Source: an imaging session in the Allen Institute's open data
# When the legs outrun the scene: running and visual flow pull against each other in mouse V1 and LM

For 26 minutes this mouse drove a striped pattern with its own running. Later the pattern moved by itself, and halfway through that replay the mouse happened to start running, often much faster than the stripes implied. At least one neuron in seventeen then became four to five times more active than it had been at the same running speed, or at the same stripe speed, before. These cells stayed active for as long as the discrepancy lasted, while the average activity of the cortex did not change.

They look like the error detectors that theories of prediction call for, and several tests support that reading. Others suggest something plainer: visual neurons with preferences of their own, in which running and image motion act with opposite signs. The session also showed an unexpected order across cortical depth. When the stripes vanished, a third of the cells at the top and bottom of the imaged column were excited, while the middle of primary visual cortex was suppressed.

## The system and the experiment

A running animal makes the world flow across its retina, and its visual cortex receives signals about both the flow and the running. Some neurons in primary visual cortex (V1) respond when flow suddenly stops during a run (Keller, Bonhoeffer and Hübener, 2012). One account holds that they subtract the flow that is seen from the flow that movement predicts. Another holds that they simply prefer slow motion and are amplified by running (Muzzu and Saleem, 2021).

Here a male mouse, nearly four months old, expressed a calcium indicator concentrated in the cell bodies of both excitatory and inhibitory neurons. It was imaged for 72 minutes in the first session of the protocol, with no task. The recording holds 2,210 cells, half in V1 and half in the neighbouring lateromedial area (LM), at about 50, 150, 300 and 400 µm below the surface. These depths probably correspond to layer 1 or its lower border, layer 2/3, the region of layer 4, and the top of layer 5. Activity is given as ΔF/F, the percentage rise of fluorescence above baseline.

In the coupled block, a grating advanced about 0.14 cycles for each centimetre run. Flow is expressed below as the running speed that would have produced it. The grating was interrupted 140 times for 0.35 s: it halted, went blank, or turned by 45° or 90° and drifted at a fixed rate. About 18 minutes after that block came a 6.5-minute replay of prerecorded flow, with 32 more interruptions. The mouse also saw flashed gratings, small patches and a noise movie. It ran for 47% of the session, typically at about 20 cm/s.

## 1. Some cells stay on while running exceeds flow

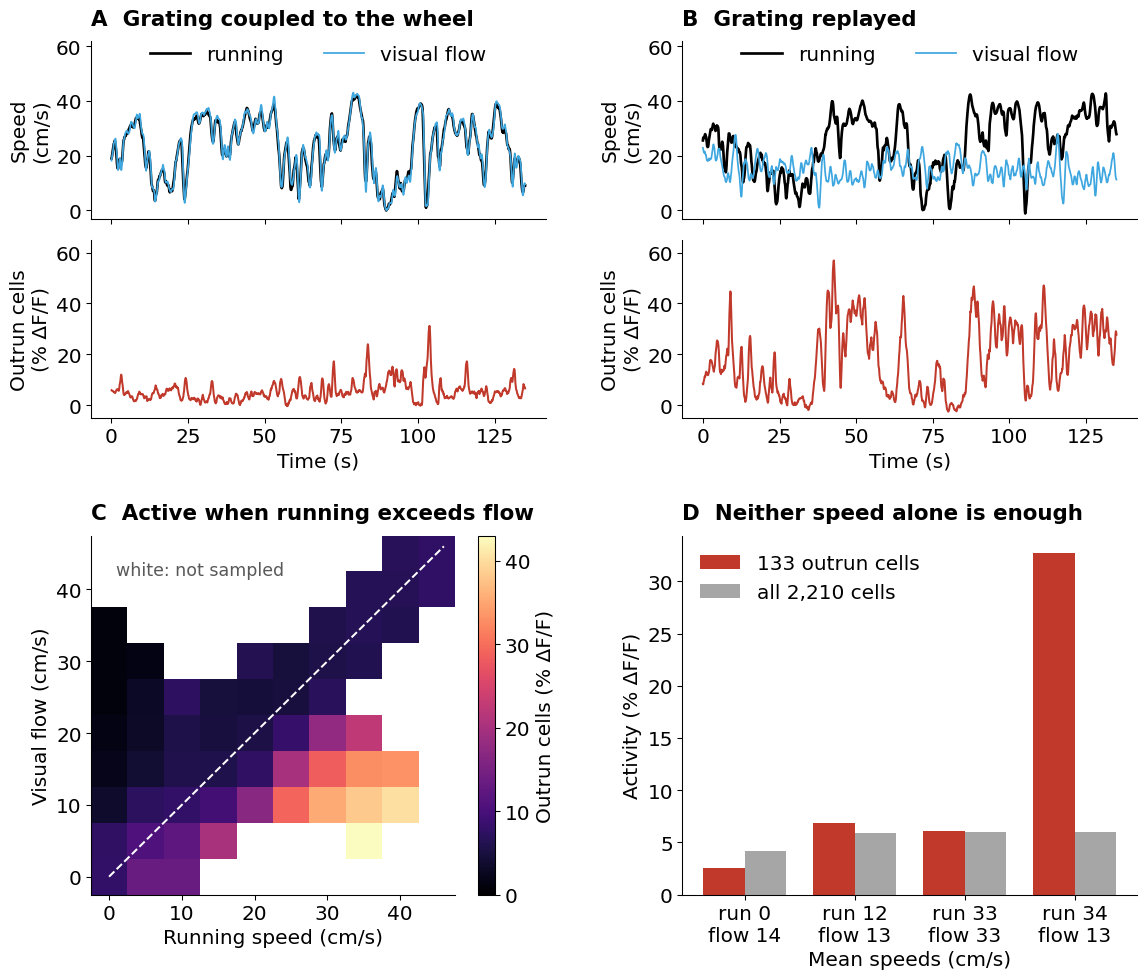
For a total of 58 s in the replay, the mouse ran at about 34 cm/s while the grating moved at about 13. In that condition 133 cells (6.4% in V1, 5.7% in LM) were clearly more active than at either speed in its usual pairing; a looser criterion admits about 10%. I call these 133 the outrun cells. They averaged 33% ΔF/F, against 6% during equally fast running with matching flow, 7% during equally slow flow with matching running, and 3% during that flow at rest (panel D). They occurred at every depth and were most common at 300 µm in V1, where they made up 10% of cells.

As a group they followed the excess of running over flow from moment to moment in the replay (correlation 0.84, against 0.76 for running alone). They held their activity through bouts of ten seconds and more, and faded only modestly over three minutes, from 38% to 29%. In the coupled block they stayed low across the whole range of speeds, apart from brief bursts (panels A to C).

The effect survives the obvious doubts. Cells chosen from one half of the data were about four times more active when outrunning in the other half. Within the same minutes of replay, the outrun cells dropped to 8% whenever running and flow happened to agree, although the pupil was just as wide. Their raw fluorescence rose by 13% while the tissue around them brightened by less than 1%. Slow change in the cortex contributes some false members: the same criterion found between 1 and 35 cells in comparable stretches of ordinary coupled running.

The simplest mechanism is excitation that grows with running, held in check by inhibition that grows with flow. While the two speeds rise together, the two inputs would cancel.

## 2. Opposition is the rule where both speeds matter

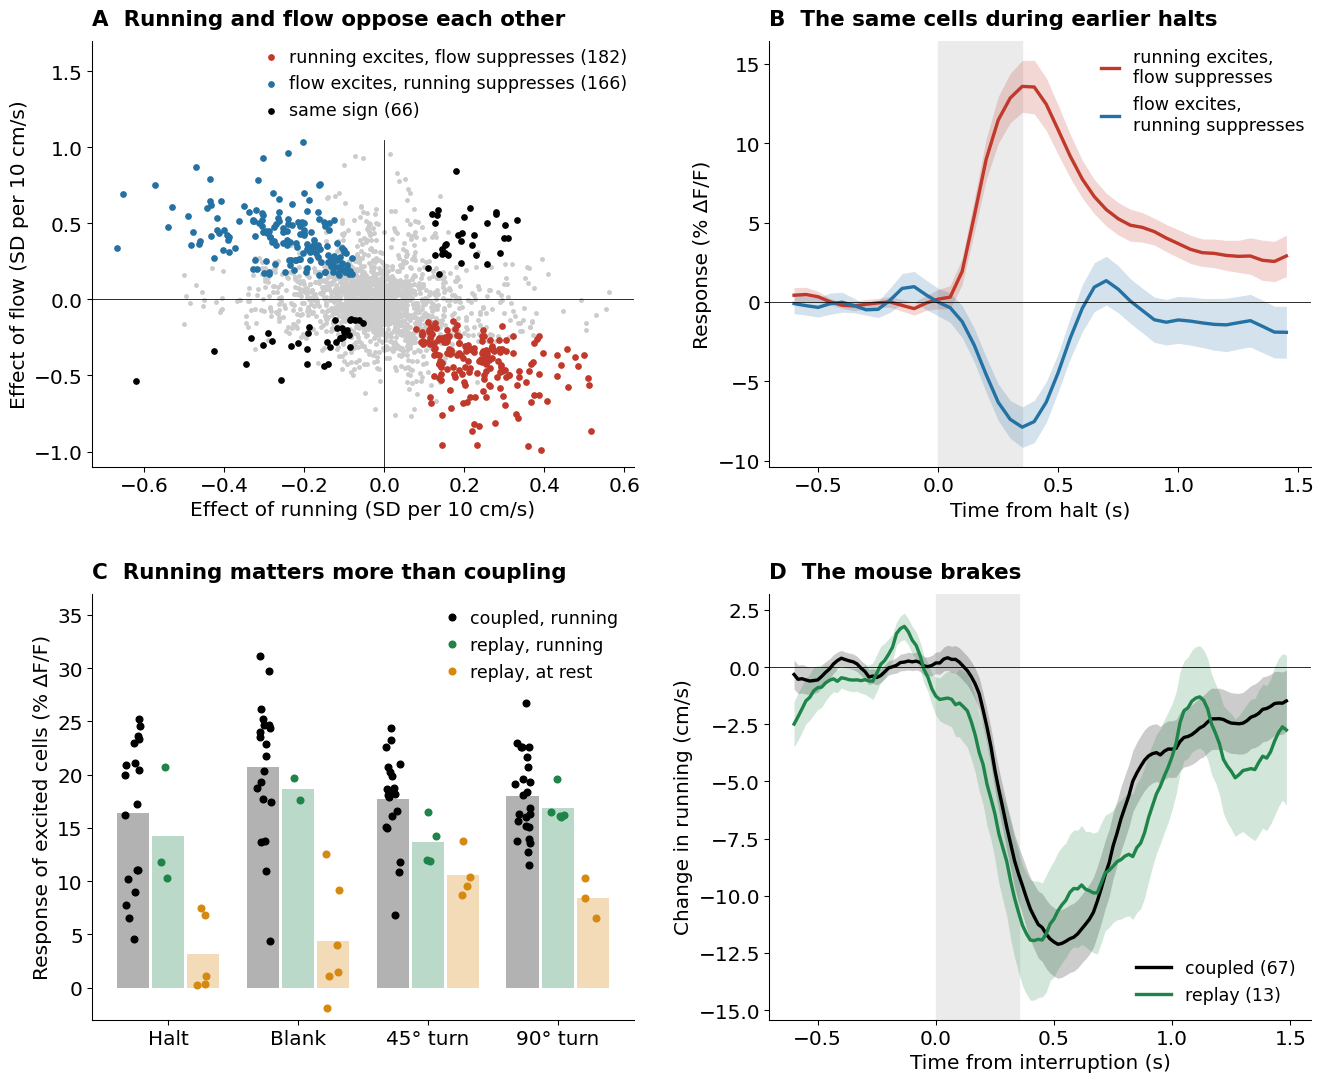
The outrun cells are one end of a broader arrangement. During running in the replay, 414 cells (19%) depended reliably on both running speed and flow speed. In 84% of them the two effects had opposite signs (panel A). Faster running excited and faster flow suppressed 182 cells, including 90 of the outrun cells. Another 166 did the reverse, and only 66 were pushed the same way by both. Shifting the activity in time left at most three opposed cells. Across the whole population the two effects correlated at about −0.4, and allowing for pupil size, eye position and background fluorescence did not weaken this.

These signs predicted how the cells had behaved 22 to 41 minutes earlier, when the coupled grating halted during a run. The running-excited group rose by 10% ΔF/F and the flow-excited group fell by 5%, each moving in that direction on 16 of 18 halts (panel B). So the dependence on flow was already present before the replay.

Gains and losses balanced. The mean of all cells was 6.0% when outrunning and 5.9 to 6.0% in the two matched running conditions. The two groups were not mirror images, however. The flow-excited cells were busy during normal coupled running, at about 10%, and fell to baseline when the mouse outran the grating.

Intracellular recordings have shown opposing motor and visual input in layer 2/3 of V1, with deep layers integrating the two differently (Jordan and Keller, 2020). Here opposition extended to LM and showed no depth gradient: it held for 88% of the doubly sensitive cells at 150 µm, 81% at 300 µm and 85% at 400 µm. The deepest plane may simply lie above the layers where the rule changes. Mutual inhibition between the two groups could produce both the opposite signs and the constant total, but that is a guess.

## 3. Some outrun cells answer halts, but they are not general error detectors

A cell that reports any shortfall of flow should respond strongly to a complete halt. As a group the outrun cells did, rising by about 11% ΔF/F while the remaining cells averaged under 1%. But a minority carried that response. Only 24% of outrun cells were reliably excited, compared with 14% of other cells, and they answered about three times as strongly as other halt-excited cells. They made up just a tenth of the 314 cells that halts excited. Sudden and sustained shortfalls therefore share a small, powerful core, and otherwise recruit different neurons.

The outrun cells also cared what was on the screen. Among flashed stimuli seen during fast running, they reached 12 to 13% ΔF/F for a stationary grating or one drifting slowly in roughly the flow direction. They reached only 5 to 6% for a grey screen or for drift the opposite way, although these depart at least as much from the expected flow. Each of these figures rests on 7 to 16 trials. Like the population at large, 88% were tuned to grating direction, but only about a quarter preferred a direction close to the flow, no more than among other cells.

Nor do the data single out subtraction. Across the coupled block and replay together, the difference between the two speeds explained 57% of the variance in the group's activity on held-out stretches. A preference for slow flow multiplied by a steep gain for fast running explained 58%. Either speed alone explained about 10% or less. That gain would have to depend on the stimulus: going from slow to fast running raised these cells about fourfold in the replay, but only about 1.5-fold during the movie or the flashes.

My reading is that these neurons respond to a visible pattern moving slowly relative to the animal's own pace. A downstream area could use that as an error. It could equally use it as a cue to distance, since far surfaces slide past slowly. This session cannot choose between the two.

## 4. Interruptions slow the mouse, whether or not it controls the scene

During coupled running, halts excited 14% of cells, blanks 19%, 45° turns 27% and 90° turns 33%, where chance would give about 0.5%. The responses reached half height in 0.14 to 0.21 s. Turns mostly recruited cells that already liked the new direction: across cells, the response correlated at about 0.6 with the preference for that direction in flashed gratings.

Control over the grating was not needed (panel C above). When the mouse ran during the replay, the same cells gave 77 to 94% of their coupled response. The animal's state mattered much more. With the mouse at rest, its pupil small and the grating still moving, responses to halts and blanks shrank to about a fifth, and responses to turns to about half. This agrees with Muzzu and Saleem's finding that such responses need no coupling and grow with running. But the replay held only 14 running events, too few to exclude an added effect of coupling, as found in mice raised with coupled flow (Vasilevskaya and colleagues, 2023). An expectation learned earlier could also carry into the replay.

The mouse itself reacted (panel D above). About 0.2 s after an interruption it began to brake, losing on average 10 cm/s from a speed of 24, against 1 cm/s at random moments. It seldom stopped, and regained most of its speed within the next second. It braked just as hard in the replay, and not in response to the regular flashes.

Braking does not explain the cortical response. Spontaneous slowdowns of similar size changed the same cells by less than 1% ΔF/F, compared with 16 to 21% for interruptions. Probably both cortex and legs are answering an abrupt break in a steady scene, and running, or the arousal that accompanies it, raises the gain of the cortical answer.

## 5. A blank excites the top and bottom of the column

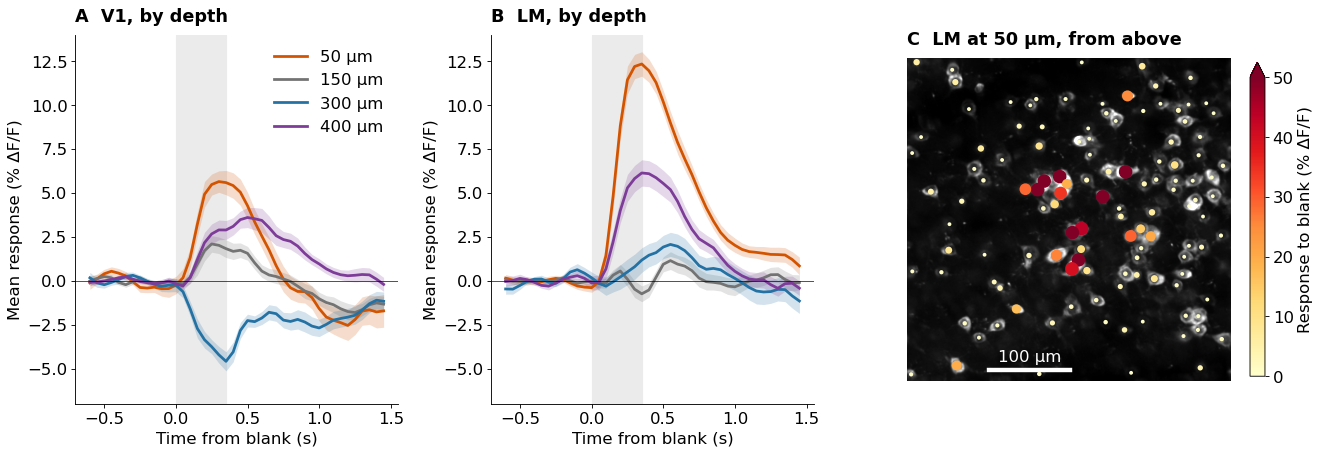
When the grating vanished during a run, the depths disagreed. From the surface downward, the blank excited 34%, 16%, 6% and 32% of V1 cells. In LM the figures were 37%, 13%, 17% and 28%. Mean activity at 300 µm in V1 fell on all 20 trials, and 22% of the cells there were reliably suppressed. At 50 µm it rose on all 20 trials in both areas, and almost no cell was suppressed. These responses began before the grating came back.

The shallowest and deepest planes were scanned simultaneously, so light leaking between them could mimic this pattern. But cells lying directly above one another were barely correlated (at most about 0.2), and responding cells brightened at least three times as much as their surroundings.

The largest mean response came from a small patch at the top of LM (panel C). Twelve cell outlines, representing about eight distinct neurons, carried three quarters of that plane's net response. All lay within about 90 µm of a common centre, and the strongest reached nearly 200% ΔF/F. The blank-excited cells of this plane were selective among interruptions: 70% also answered the 90° turn, but only 20% the 45° turn.

Context seems to matter too. Across all depths, blank-excited cells gave 17% ΔF/F when the steady grating vanished during slow running. They gave only 4% to a slightly shorter blank within a rapid sequence of changing gratings, at a similar pace.

The fall at 300 µm in V1 is what a layer driven by the thalamus should do when contrast disappears. The rise above and below could be release from inhibition that a long-lasting grating maintains. Some interneurons are known to be suppressed by high contrast (Millman and colleagues, 2020), and the sparse cells at 50 µm probably include many interneurons. Thalamic input to layer 1 of V1 arrives in patches (D'Souza and colleagues, 2019), so the LM cluster might mark such a module. One patch in one mouse makes that only a guess.

## 6. At rest, activity dips after each flash begins and ends

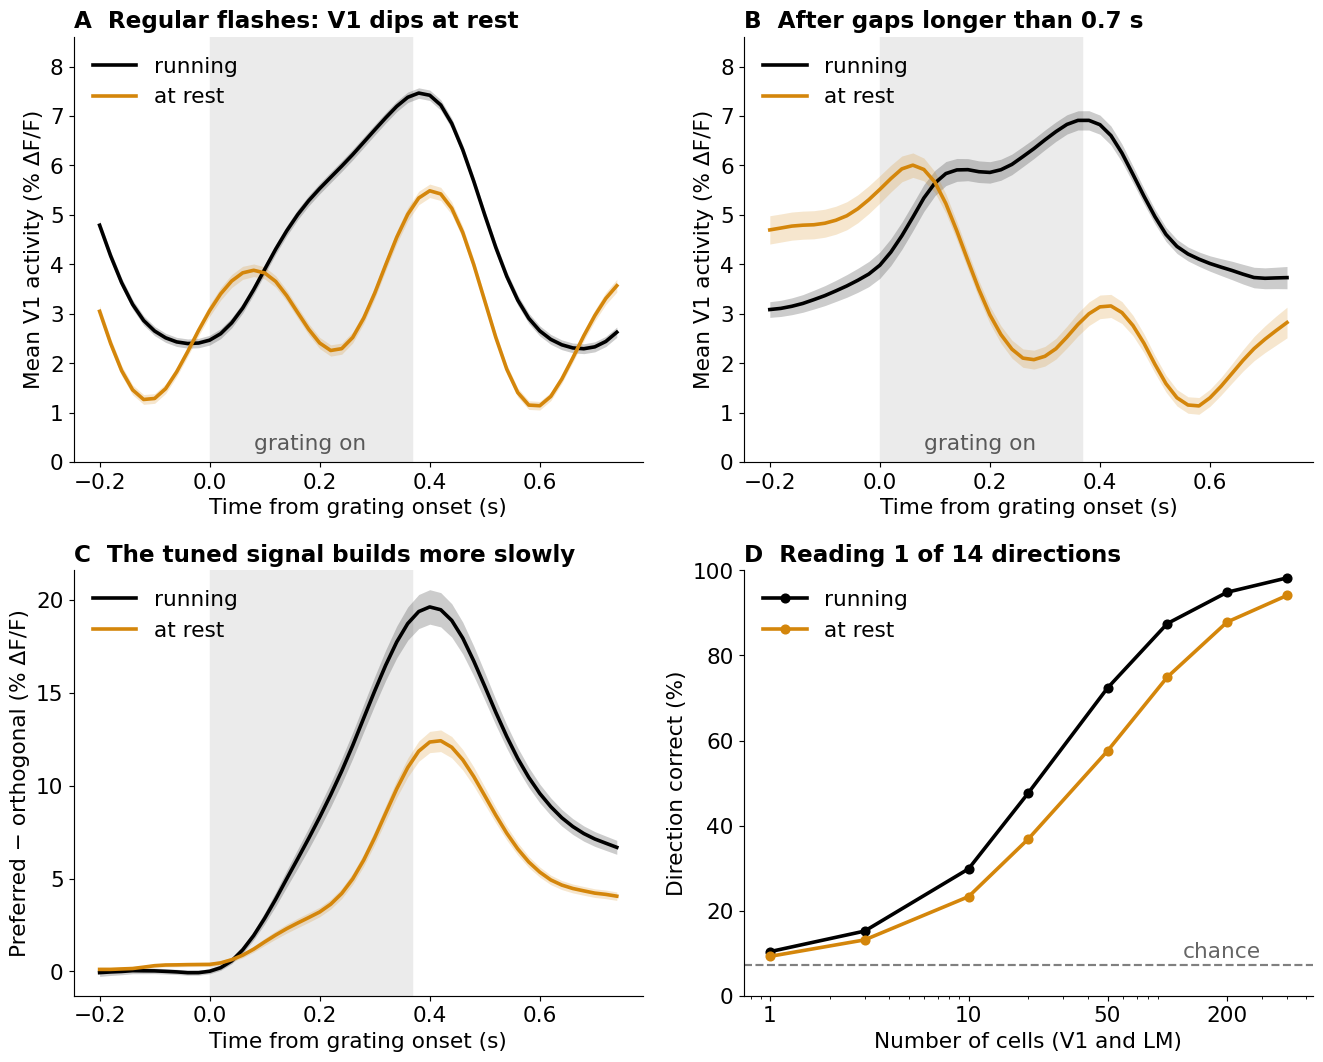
In the running mouse, a flashed grating produced one smooth rise of activity. At rest, the population dipped about 0.25 s after onset, while the grating was still on, and peaked at 0.4 s (panel A). V1 fell and then rose again in this way on 64% of resting trials and 7% of running trials. So did a third of individual cells at rest, and the tissue between them. The depth of the dip varied together in V1 and LM from trial to trial (correlation 0.66).

A second dip followed the grating's disappearance by about the same delay, and the hump near onset is partly the recovery from it. After long, irregular gaps, a repeated grating mainly suppressed resting V1, from 5% to 2% ΔF/F, whereas it excited running V1 (panel B).

Information about the stimulus began to arrive equally early in both states, but built more slowly at rest. The difference between responses to preferred and orthogonal gratings reached half height at 0.22 s in running V1 and at 0.28 s in resting V1 (panel C). In LM it slipped from 0.17 to 0.24 s. Running also enlarged this signal, 1.6-fold in V1 and 1.3-fold in LM. The delay appeared both early and late in the session, so fatigue is an unlikely cause.

Each change on the screen may set off a wave of inhibition in the resting cortex. Visual stimuli are known to evoke a 3 to 5 Hz rhythm that lowers cortical responsiveness (Einstein and colleagues, 2017), and this rhythm involves the visual thalamus (Nestvogel and McCormick, 2022). The dips might be related to it. But the screen itself changed about three times a second, so their spacing is no evidence of an intrinsic rhythm.

## 7. Nearly every cell responds, and preferences hold

Grating direction influenced 88% of cells, though in only 47% did it explain more than a tenth of the trial-to-trial variance. The movie drove 94% repeatably. By a lenient count just 24 cells, about 1%, responded to nothing shown. Fifteen of them lay at 50 µm, and most showed few clear calcium events, so they may be poorly measured rather than indifferent. Cells that never fired may not have been detected at all.

Of 1,475 cells tuned in two grating blocks 32 minutes apart, 80% kept their preferred orientation to within 22.5°, where chance would give 38%. They did so although the mouse mostly ran in the first block and mostly rested in the second. This suggests that lasting connections set what a cell prefers, while state mainly sets the strength and timing of its answer.

Small random groups of cells were informative, more so during running (panel D). Overall, ten cells identified which of 14 directions had been shown on 25% of held-out trials, 50 cells on 61%, and 200 on 88%, against a chance level of 7%. Fifty cells captured 54% of the variance in running speed over the session, and 200 captured 73%.

One readout was misleading. Trained in the coupled block, the whole population reported running speed almost perfectly, with 95% of variance explained. While the mouse ran in the replay, that same readout followed the grating about three times more strongly than the legs. Much of what looked like a code for running was a code for the flow that running caused.

## What one session can carry

The central result rests on three minutes of spontaneous running in one mouse, supported by the independent halts earlier in the session. Layers are inferred from depth, with one field at each, and excitatory and inhibitory cells could not be told apart. Within those limits, V1 and LM carry a continuous, distributed signal of how movement compares with image motion. Whether experience tuned its balance point to this particular wheel and grating is unknown. Changing the coupling between the two, and seeing whether the outrun cells shift their threshold, would test it.

